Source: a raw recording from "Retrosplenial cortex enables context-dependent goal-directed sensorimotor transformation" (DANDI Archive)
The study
Thirsty head-fixed mice learn to lick for water within 1 s of a 3 ms single-whisker deflection, but only while one of two background noises plays; licking after a 10 ms tone is always rewarded. The authors ask how context changes the flow of cortical activity from sensation to movement.

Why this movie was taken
It is one of many sessions in calcium-indicator or calcium-insensitive control mice, not chosen for its content. Awake male mouse RD039; left dorsal cortex through the cleared skull, widefield; single cells not resolved. GCaMP6f in layer 2/3 excitatory neurons (line inferred): brighter means more population calcium, but blood volume and movement also alter brightness. One dF/F panel, each pixel's 25th percentile subtracted, black -2.9% to white +5.5%, no haemodynamic, motion or bleaching correction. 200 frames, 0.15 s each (15 raw frames averaged), 0-29.85 s; 27.8 µm pixels, enlarged 2x. Anterior right, lateral up, midline at bottom; top right corner is outside the brain. Brown noise (whisker not rewarded): 2.9 s whisker, no lick response; 16.4 s tone, lick ~16.8 s, water; 23.6 s whisker, lick ~24.4 s, no water. Other movements unlisted. Approximate atlas positions (x from left, y from top, %): whisker S1 (36,42), whisker S2 (34,26), auditory (26,18), tongue/jaw S1 (61,41), tongue/jaw M1 (74,52), anterolateral motor (80,66), whisker M1/M2 (70,81), retrosplenial (43,90).

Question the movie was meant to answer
Does cortical brightness change around whisker, tone and licking events, where and when, and do trials differ?

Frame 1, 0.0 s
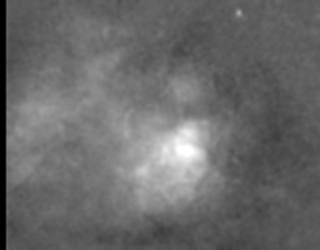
The excitatory neurons of layer 2/3 in the left dorsal cortex carry sensory input toward action, and GCaMP6f reports their pooled calcium, which rises with spiking and lags it by tens to hundreds of milliseconds. In other work on this kind of task, a whisker deflection reaches barrel cortex (whisker S1) through the thalamus. Activity then spreads to whisker S2 and whisker motor cortex and, if the mouse is going to lick, to tongue/jaw and anterolateral motor cortex. Brown noise signals that whisker-triggered licking will go unrewarded, while a tone still earns water, so the movie tests whether the same touch travels differently when it is withheld from action or drives a lick.

The cortex is already active 2.9 s before the first whisker stimulus. The strongest calcium signal lies medial to tongue/jaw S1 and anterior to whisker S1, probably in limb sensorimotor cortex, and it grades into weaker activity posteriorly and medially, where hindlimb and trunk areas would lie. A fainter patch sits near tongue/jaw S1. Whisker S1 is only slightly raised, and anterolateral motor cortex is near its low baseline. A spontaneous limb or postural movement would explain this pattern, though no movement record confirms it, and uncorrected blood volume could contribute.

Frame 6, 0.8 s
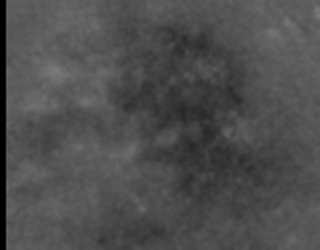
The layer 2/3 neurons of limb sensorimotor cortex end their spontaneous bout, still without any task stimulus. Their calcium signal stays high until about 0.3 s, with its peak spreading posteriorly within the patch, then collapses by 0.8 s. A drop over a few hundred milliseconds fits GCaMP6f decay after the population stops firing together.

While the limb signal is still high, a weaker wave of activity appears posterolaterally. It starts near auditory cortex at about 0.2 s, extends along the posterior border of the whisker S2 and S1 areas by 0.3–0.5 s, and then fades. Spontaneous propagation between connected areas or sensory feedback from a movement could explain this; the movie cannot separate them.

By 0.8 s, tongue/jaw S1 and the former limb focus lie below baseline. Firing may have dipped after the bout, but a delayed rise in blood volume, which absorbs light, could produce the same darkening.

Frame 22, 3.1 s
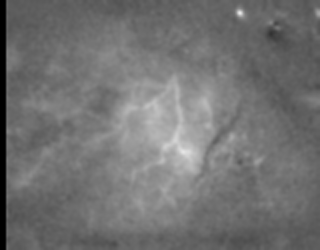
Tongue/jaw and neighbouring sensorimotor populations become active before the whisker stimulus, so the touch at 2.9 s arrives in a cortex already in motion. Dimming first deepens and broadens through central and posterior cortex by 1.2 s, which favours delayed blood-volume absorption, though reduced firing may contribute. Brightness near tongue/jaw M1 builds from about 1.2 s, followed by a focus posterolateral to tongue/jaw S1 at 2.4 s and a patch beside tongue/jaw S1 at 2.7 s, as the frontal signal reaches toward anterolateral motor cortex. Unrecorded orofacial or limb movement could drive this.

At 3.0 s, about 0.1 s after the touch, whisker S1 steps up by about 1% and whisker S2 rises beside it, more than the brain-wide increase at that moment. In other work a single-whisker deflection evokes these same two foci (PMC8285666), so a sensory response is likely, although the neighbouring face area rises too. By 3.1 s limb cortex brightens broadly and tongue/jaw S1 stays high, while tongue/jaw M1 and anterolateral motor cortex no longer rise, so the touch response merges with movement-related activity.

The branching vessel, brightening since 2.0 s, may hold less blood, and new paired bright and dark spots at the anterolateral edge suggest movement, so not all of this change is calcium.

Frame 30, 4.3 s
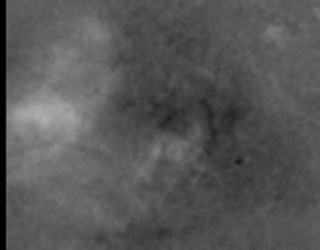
The limb sensorimotor populations run through another bout much like the one at the start, so movement probably explains more of this broad signal than the touch does. Calcium peaks in the anterior limb focus, probably forelimb cortex, at 3.3 s. Activity then strengthens posteromedially, probably in hindlimb or trunk cortex, at 3.6–3.8 s. The anterior focus recovers in a smaller second pulse at about 4.0 s before both foci weaken by 4.2 s and nearly vanish by 4.3 s. Whisker S1 and S2 no longer stand out: their early rise after the touch has been absorbed into the general increase. Anterolateral and whisker motor cortex stay weak, consistent with the touch not leading to a lick.

Posterior cortex, probably visual, brightens from 3.3 s, dips with the limb signal, and reaches its own peak at 4.1–4.2 s as the limb bout ends, with a weaker band reaching toward auditory cortex. This may reflect arousal or sensory feedback. The paired spots largely fade by 3.8 s, suggesting the movement subsides. By 4.3 s, dark vessels and dim tissue around tongue/jaw cortex suggest rising blood volume alongside calcium decay.

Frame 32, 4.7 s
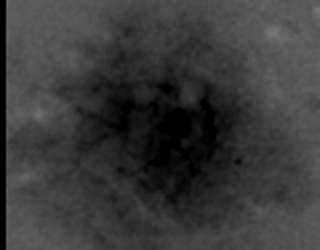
The cortex is now dominated by what follows the bout: calcium decays while blood volume probably rises in the tissue that was just active. Dimming starts around the anterior limb focus and spreads by 4.5 s toward whisker S1. By 4.7 s it has also taken over the lingering posteromedial limb patch, and the former limb foci fall below the -2.9% display floor, so their true depth is hidden. GCaMP6f decay alone should return the signal toward baseline rather than carry it this far below. Branching dark lines, probably vessels, also sharpen beside whisker S1, and the anterior vessel darkens and widens. A delay of about 1 s after the limb peaks fits functional hyperaemia, though reduced firing could add to it.

The probable visual focus loses its signal too, leaving a faint remnant. Frontal and lateral margins change much less, and tissue near tongue/jaw S1 stays relatively bright. Whisker S1 darkens as part of this broad sweep, so its dimming cannot be read as touch-evoked inhibition.

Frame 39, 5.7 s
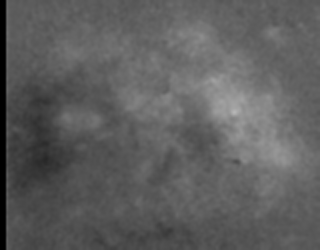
The cortex leaves the post-bout low and re-engages frontally, starting in orofacial sensorimotor areas. The low peaks in limb cortex at 4.8 s and eases from 5.0 s, while the probable visual area, whose activity had outlasted the limb bout, stays darkest until about 5.4 s. This staggered order fits a local aftermath following each area's own activity. Posterior cortex loses about 2% in a single 0.15 s step, so falling calcium probably contributes strongly there. The slower recovery of the centre, about 3% in 0.6 s, is less telling, because a calcium-insensitive mouse in the same task brightens by a similar amount over that time; clearing blood could account for much of it.

From 5.4 s, calcium probably rises in a band through tongue/jaw M1 and the lateral side of anterolateral motor cortex, with weaker lateral patches. By 5.7 s whisker S1 also brightens modestly, and a small focus appears posteromedial to auditory cortex. Starting about 2.5 s after the touch, with no lick response, this looks spontaneous, perhaps tied to unrecorded orofacial movement.

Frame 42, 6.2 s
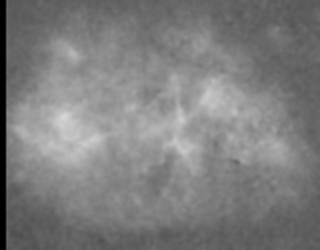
The layer 2/3 populations of posterior cortex switch from their low to strong activity within about half a second, after the orofacial areas had re-engaged. The small focus posteromedial to auditory cortex, probably in visual or neighbouring association cortex, strengthens by 5.8 s. The surrounding area, darkest at 5.7 s, brightens around it and then medially, while a focus beside auditory cortex grows by 6.2 s. So fast a reversal favours calcium, although clearing blood could lift the baseline.

The orofacial band peaks near 5.8 s, dims at 6.0 s and partly returns between tongue/jaw S1 and M1. A small focus at the anterior edge of whisker S1 is weaker by 6.2 s. The former posteromedial limb focus stays relatively dim, unlike in the earlier limb bouts. With no stimulus here, spontaneous front-to-back recruitment, arousal or an unrecorded movement could explain this. The branching bright lines in central cortex follow vessels, so they probably report reduced blood absorption or tissue movement rather than neuronal firing.

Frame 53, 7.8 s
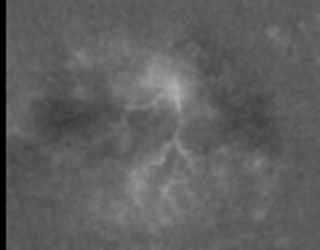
The visual and association populations of posterior cortex let go of their bout in two steps, and activity moves to face somatosensory cortex. Their calcium dims by 6.8 s, partly recovers into two smaller foci at 7.2 s, then collapses by 7.5 s. Tongue/jaw S1 also re-fires, with a compact focus at its anterior side at 7.2 s that is fading at 7.5 s. A neighbouring patch then appears posterolaterally and by 7.8 s fills the region between tongue/jaw S1 and the whisker areas, probably snout or lip S1. This shift in about 0.6 s, without a task stimulus, could reflect a changing orofacial movement or spontaneous spread.

Posterior cortex and the lateral side of tongue/jaw M1, recently active, are now darkest, again suggesting a local aftermath of reduced firing plus rising blood volume. The former posteromedial limb focus briefly brightens at 7.5 s. Vessels still shine against dimmer tissue, so part of the new patch's brightness may be vascular.

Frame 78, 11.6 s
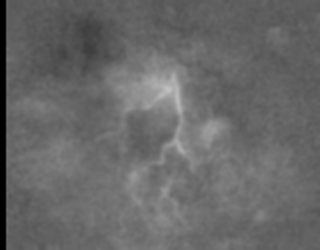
The posterior populations fire two further bouts between stimuli, and only the first recruits limb-related cortex. The snout or lip S1 patch extends into tongue/jaw S1 at 8.3 s and fades by 8.4 s, as a focus appears between auditory cortex and whisker S2. At 8.7 s the posteromedial limb area, probably hindlimb or trunk, fires strongly together with the probable visual and association areas that were darkest at 7.8 s. By 9.0 s the medial activity has shifted beside retrosplenial cortex while the posterior signal holds. In other work these areas are strongly interconnected, so spontaneous co-activation, arousal or a body movement is plausible.

Most of this is gone by 9.6 s. At 10.4 s a compact, probably visual focus re-fires with a patch at the anterior edge of whisker S1, but the limb and retrosplenial sides stay quiet, so the two bouts recruit different networks. A strong auditory focus follows at 10.5–10.8 s with no listed tone, showing that this area also fires spontaneously or to unlisted sounds.

By 11.6 s activity has returned to face S1, with a new focus between tongue/jaw S1 and M1, perhaps reflecting orofacial movement. Auditory cortex is now darkest, consistent with reduced firing plus rising blood volume.

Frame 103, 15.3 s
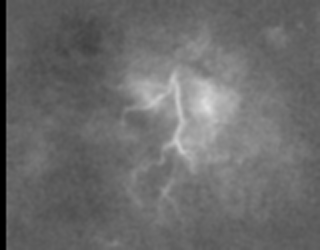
The cortex runs one more posterior bout and then shifts to orofacial areas, still without a stimulus. The face S1 patch contracts to a compact focus in probable snout or lip S1 by 12.2 s while the probable visual area is at its darkest, yet by 12.8 s that posterior region holds the strongest calcium signal, a local reversal too fast and too confined to be mainly blood clearing. It broadens and weakens by 13.5 s, as face S1 darkens where it had just been active, again fitting a local aftermath.

By 14.1 s activity refocuses posteromedial to whisker S1, probably in association cortex, with a medial patch reaching toward whisker motor cortex; in other work these areas are connected.

From 14.6 s the snout or lip patch strengthens and peaks at 15.2 s, while posterior and medial signals fade. Activity then moves forward into tongue/jaw S1, which by 15.3 s is the brightest focus and extends toward tongue/jaw M1. Unrecorded mouth or face movement could explain this. Because it comes about 1.1 s before the tone with no listed lick, orofacial activity alone need not signal a lick.

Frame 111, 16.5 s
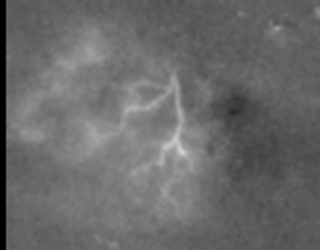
The auditory cortex now brightens as the rewarded tone at 16.4 s arrives, making a sound-evoked response plausible. The signal jumps by about 1.2% near auditory cortex at 16.5 s, in the first 0.15 s step after the tone, and continues posteriorly in an arc toward probable visual cortex. The tone cannot claim all of it: the probable visual and association populations were already active by 15.9 s, with a small spot near auditory cortex, so spontaneous activity, and perhaps arousal, overlaps the response.

Limb sensorimotor cortex starts to rise in the same step, by about 0.9%, roughly 0.3 s before the detected lick. This is the first sign of the coming movement, and paired bright and dark spots at the anterolateral edge suggest that movement is beginning.

Before the tone, tongue/jaw S1 peaks until about 15.5 s, then collapses by 15.9 s, and the snout or lip patch fades even sooner. The lateral side of tongue/jaw M1 darkens from 15.9 s and the low spreads toward anterolateral motor cortex, fitting reduced firing plus blood volume. The coming lick therefore starts from a frontal low.

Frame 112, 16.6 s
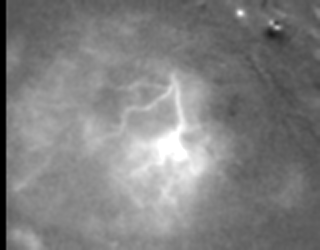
The limb sensorimotor populations fire strongly and together about 0.2 s after the tone, just before the first lick is detected, so the cue probably triggers a body or forelimb movement that accompanies the reach for water. Their rise, already begun at 16.5 s, now steepens: within one 0.15 s step calcium exceeds the +5.5% display ceiling in the anterior limb focus, and a weaker rise spreads medially and posteriorly. A step of at least 2.5% this localised is larger than any in a calcium-insensitive mouse in the same task, so firing is the likelier cause. The anterolateral paired bright and dark spots intensify too, supporting movement but also warning of motion artefact.

Tongue/jaw S1 climbs in the same step, from about 0.5% to 2.7%, so orofacial sensory cortex joins before the lick detector registers contact; early mouth movement is a likely drive. Tongue/jaw M1 and anterolateral motor cortex mainly lose their low, with only a faint patch farther anteromedially, so the expected motor areas do not lead. The focus near auditory cortex merges into a broad posterior rise, consistent with a brief sound response overlapped by arousal. A patch at the posteromedial margin appears with the movement signs and is probably vascular or motion-related.

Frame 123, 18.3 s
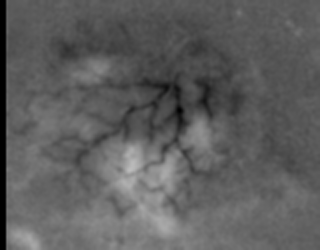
The limb and orofacial sensory populations carry the cortex through the first lick and water, and the calcium signal moves in waves. Tongue/jaw S1 peaks first, at about 4.1% at 16.8 s as the lick is detected, forming a compact patch joined to the limb focus. Having begun to rise before contact, it cannot be mouth feedback alone. It falls to 1.8% by 17.1 s, while the limb signal broadens above the display ceiling until 17.1 s. A faint frontal patch medial to anterolateral motor cortex strengthens by 17.0 s, while tongue/jaw M1 shows no clear focus. Activity then shifts posteromedially, probably to hindlimb or trunk cortex, by 17.4 s, fades, and re-ignites anteriorly at 18.0 s, suggesting a second body or forelimb movement.

Auditory cortex falls into a compact low by 17.2 s, a likely aftermath of its brief response. A modest focus emerges between it and whisker S2 from 17.7 s.

The branching vessels lose their brightness relative to tissue from about 17.1 s, match it near 17.9 s and are sharply dark by 18.3 s, when the limb signal has broken into patches. This gradual turn within about 1.5 s of the bout's start fits functional hyperaemia, although paired bright and dark vessel edges indicate tissue movement too.

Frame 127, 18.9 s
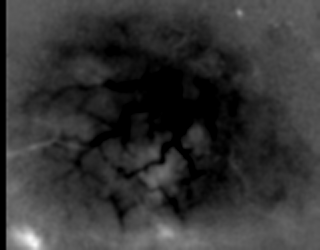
Blood supply now catches up with the limb bout: the branching vessels, probably arteries, dilate and darken first, and the tissue follows. Darkness thickens along the trunk near tongue/jaw S1 and its branches by 18.5-18.6 s, while limb patches between them stay bright. By 18.9 s it merges across tongue/jaw S1 and neighbouring cortex below the display floor. This vessel-first order, about 2 s after the 17.0 s limb peak, strongly supports functional hyperaemia, and a calcium-insensitive mouse in the same task shows a similar dark branching pattern within 2 s of licking. Ending calcium signals contribute, and motion texture at the anterolateral margin at 18.8 s warns of tissue shift.

Some limb populations probably keep firing against this absorption: the posterior patch fades, but a more anteromedial one peaks at 18.6 s and fades only by 18.9 s. The intense brightening at the posteromedial margin until 18.8 s is edge-shaped, lies beside a vessel-like line and swells when movement texture appears, so it is more likely vascular or motion-related than neuronal. Tongue/jaw M1 also darkens and anterolateral motor cortex dims slightly, so ongoing licking activity could be hidden.

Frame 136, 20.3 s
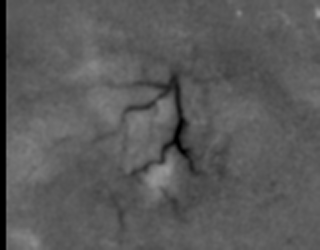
The limb-centred cortex drains the blood response that followed the tone-lick bout, and the tissue recovers before the vessels. The low still fills the centre at 19.2 s, then retreats; tissue between the branches is near baseline by 20.1 s while the trunk and branches stay dark and narrow. This fits arteries and smaller vessels returning toward resting volume about 3 s after the limb peak, although display clipping exaggerates their width. The last tissue to clear, beside the anterior branch, had held an active patch at 18.9 s, again suggesting a local aftermath.

A posteromedial limb population, probably hindlimb or trunk, dims at 19.2 s but stands out by 20.1 s, suggesting persistent or renewed firing. The focus between auditory cortex and whisker S2 peaks at 19.2–19.4 s, then weakens. The posteromedial margin flickers again, often with a vessel-like line and movement texture, as expected of a vascular or motion signal. Tongue/jaw M1 and anterolateral motor cortex show no clear focus as the absorption lifts.

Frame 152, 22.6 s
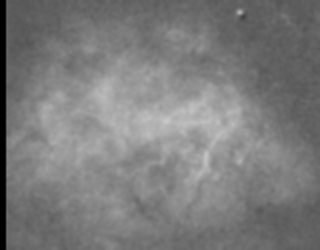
The layer 2/3 populations fall into an alternating rhythm of bout, low and bout, with no task stimulus. Calcium has risen at whisker S1 and across probable visual and association cortex by 20.4–20.6 s, and by 20.7 s the posteromedial limb patch is gone. A brief brain-wide dimming at 20.9 s comes with darkened vessels and midline and sharp texture, so it is probably movement rather than a pause in firing. At 21.0 s the bout is broad again, with a patch medial to tongue/jaw S1. It collapses within 0.3 s, and posterior cortex is darkest by 21.9 s. A low this soon after the bout probably reflects mostly reduced firing, perhaps a synchronised pause of quiet wakefulness, with some blood absorption.

Face S1 recovers first, by 22.2 s. By 22.6 s the posterior low has reversed and activity spans posterior cortex, whisker S1 and tongue/jaw S1, with modest frontal spread; arousal or unrecorded movement could contribute.

The dark arterial branches fade by 21.9 s, completing the slow vascular recovery. The touch at 23.6 s is still 1 s away, so this whisker S1 signal is not touch-evoked.

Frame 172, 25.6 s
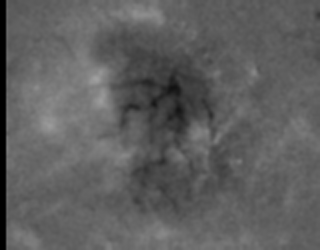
The layer 2/3 network turns this unrewarded touch into a probable whisker response and then a strong limb-centred bout around a lick. The earlier bout has largely faded by 23.1 s, and whisker S1 is near 0.3% as the touch arrives. At 23.7 s, about 0.1 s after touch, whisker S1 steps up to 1.7% and whisker S2 and neighbouring lateral cortex rise with it, while tongue/jaw S1 and limb cortex barely change. In other work a single-whisker deflection evokes this same pair of foci (PMC8285666), so a sensory response is likely, though one trial cannot exclude coincident spontaneous firing.

Limb sensorimotor calcium climbs from 24.0 s and exceeds the display ceiling by 24.3 s, just before the ~24.4 s lick, as movement texture appears anterolaterally. Tongue/jaw M1 rises by about 1.5% and anterolateral motor cortex by less, without leading. Tongue/jaw S1 rises only from about 0.6% to 2.0%, far less than around the rewarded tone lick, so the limb response repeats but the orofacial one does not.

Limb activity collapses to a posteromedial remnant by 25.2 s as tongue/jaw S1 dims. By 25.6 s sharply dark arterial branches and surrounding tissue fit functional hyperaemia about 1 s after the bout, with calcium decay contributing. Small foci posterior to whisker S1 persist.

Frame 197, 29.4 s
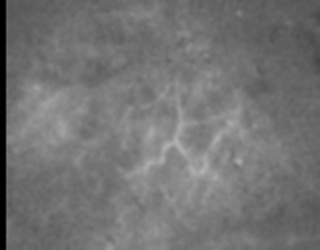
The cortex now clears the blood response to its touch–lick bout, faster than after the longer tone–water bout. The low deepens into tissue across limb cortex and extends medially until about 26.1 s as the arterial branches lose contrast; by 26.4 s the lateral side is already clearing. By 26.9 s it has shrunk to a sharply bounded wedge in limb cortex, without dark vessels. That suggests reduced limb firing contributes too, unlike the tone trial, where vessels stayed dark after tissue recovered.

Around it, populations resume alternating. Probable visual and association cortex stays active throughout the limb low, with bright foci at 26.4 s, but drops at 27.2 s and is dark by 27.6 s. Snout or lip S1 and tongue/jaw S1 brighten by 27.2 s, and a compact focus appears in auditory cortex at 27.3–27.5 s. With no listed tone, spontaneous firing or an unlisted sound could explain it, so auditory brightening alone does not identify a tone response. The face activity fades, and visual cortex partly re-brightens by 29.4 s.

The branches turn bright from about 27.2 s, probably as arteries narrow, either to resting calibre or below it; this is not neuronal firing.

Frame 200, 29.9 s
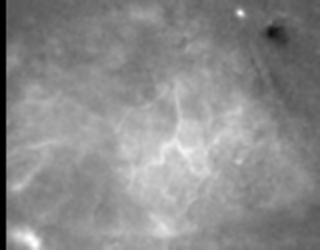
The limb sensorimotor populations launch another bout as the movie ends, about 6 s after the last stimulus and with no listed lick, so a self-initiated body or limb movement is the likeliest cause. Their calcium signal begins rising by 29.6 s, strengthens through the anterior limb focus at 29.7 s and spreads medially by 29.9 s, staying weaker than the tone and touch–lick bouts. Tongue/jaw M1 rises with it by about 1.4%, to its highest level of the movie, although no lick is listed, while anterolateral motor cortex gains only modestly. A patch posterior to whisker S1 peaks at 29.7 s and then fades into a broad posterior rise.

The paired bright and dark spots appear anterolaterally from 29.7 s, about one frame after the rise begins, supporting movement and leaving artefact possible. The intense streaks at the posteromedial and medial margins and the sharpening posterior lines are probably vascular or motion signals.

Because similar limb bouts arise with and without licking, movement explains the limb differences between trials better than touch or context alone; these three trials cannot isolate a context effect.

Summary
Layer 2/3 excitatory populations of dorsal cortex fire in shifting regional bouts, movement probably drives many of them, and local blood supply follows the strongest. Limb sensorimotor cortex was active at 0.0 s without a stimulus and again at 3.1-4.1 s, after the first touch. The signal there then fell below baseline by 4.7 s. Between stimuli, activity moved among orofacial cortex (5.7 s, 15.3 s), probable visual and association cortex (6.2-12.8 s), a posteromedial limb patch (8.7 s), auditory cortex (10.7 s) and face S1, often leaving a low where it had just been. The tone at 16.4 s was followed by auditory brightening and the start of a limb rise at 16.5 s, then a strong limb bout with tongue/jaw S1, which peaked as the lick was detected at 16.8 s. Arterial branches darkened by 18.3 s, tissue followed by 18.9 s, and vessels stayed dark at 20.3 s after much of the tissue had recovered. The touch at 23.6 s was followed by a whisker S1 and S2 step (23.7 s), a limb bout (from 24.0 s, above the display ceiling by 24.3 s) and a lick, then vessel darkening by 25.6 s. A further bout began at 29.6 s without a listed event.

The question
Largely yes for where and when, not for context. Whisker S1 rises by 1.0-1.4%, with whisker S2, in the first frame after each touch (3.0 s, 23.7 s). These are its two largest steps relative to the rest of cortex in the clip, so touch responses are likely, with or without a lick. Auditory cortex jumps at 16.5 s, just after the tone, but it also brightens without a listed tone at 10.7 s and 27.5 s. Limb cortex rises before both licks. Trials differ: the limb bout is larger around the two licks than after the no-lick touch, and tongue/jaw S1 surges to about 4% around the rewarded tone lick but only to about 2% around the unrewarded touch lick. One trial of each kind cannot say whether cue, water expectation or movement causes this. Limb bouts also occur at 0.0 s and 29.9 s without listed licks, and tongue/jaw M1 and anterolateral motor cortex show no clear lead. All three trials share one context, so its effect is untestable here; blood and motion remain uncorrected.

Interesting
1. Arterial branches darken before surrounding tissue (18.3-18.9 s), yet stay dark longer (20.3 s). Blood volume may rise first in supplying arteries and recover there last. I am fairly confident of the order in this bout, less so of the mechanism, because the vessels did not outlast the tissue low after the second touch. A calcium-insensitive GFP mouse also shows dark branches within 2 s of licking, so this does not need calcium. Imaging vessel diameter and haemoglobin reflectance alongside calcium would test it.

2. The same branches turn bright between bouts (15.3 s, about 27.2 s onward), as branches also do in the GFP mouse, so the signal is vascular rather than neuronal. Arteries could be narrowing rhythmically or under arousal control, or returning to rest relative to a 25th-percentile baseline. Constriction below resting calibre is uncertain; two-photon diameter measurement with pupil tracking would separate these.

3. Posterior and orofacial populations alternate without listed stimuli, for example from face S1 at 12.2 s to probable visual cortex at 12.8 s. Such local reversals exceed those in the GFP mouse, whose fast changes are mostly brain-wide, so neuronal activity probably drives them. Whether they reflect competing brain states or changing facial movement is a guess. Face and body video, haemodynamic correction and simultaneous spike recordings would test it.

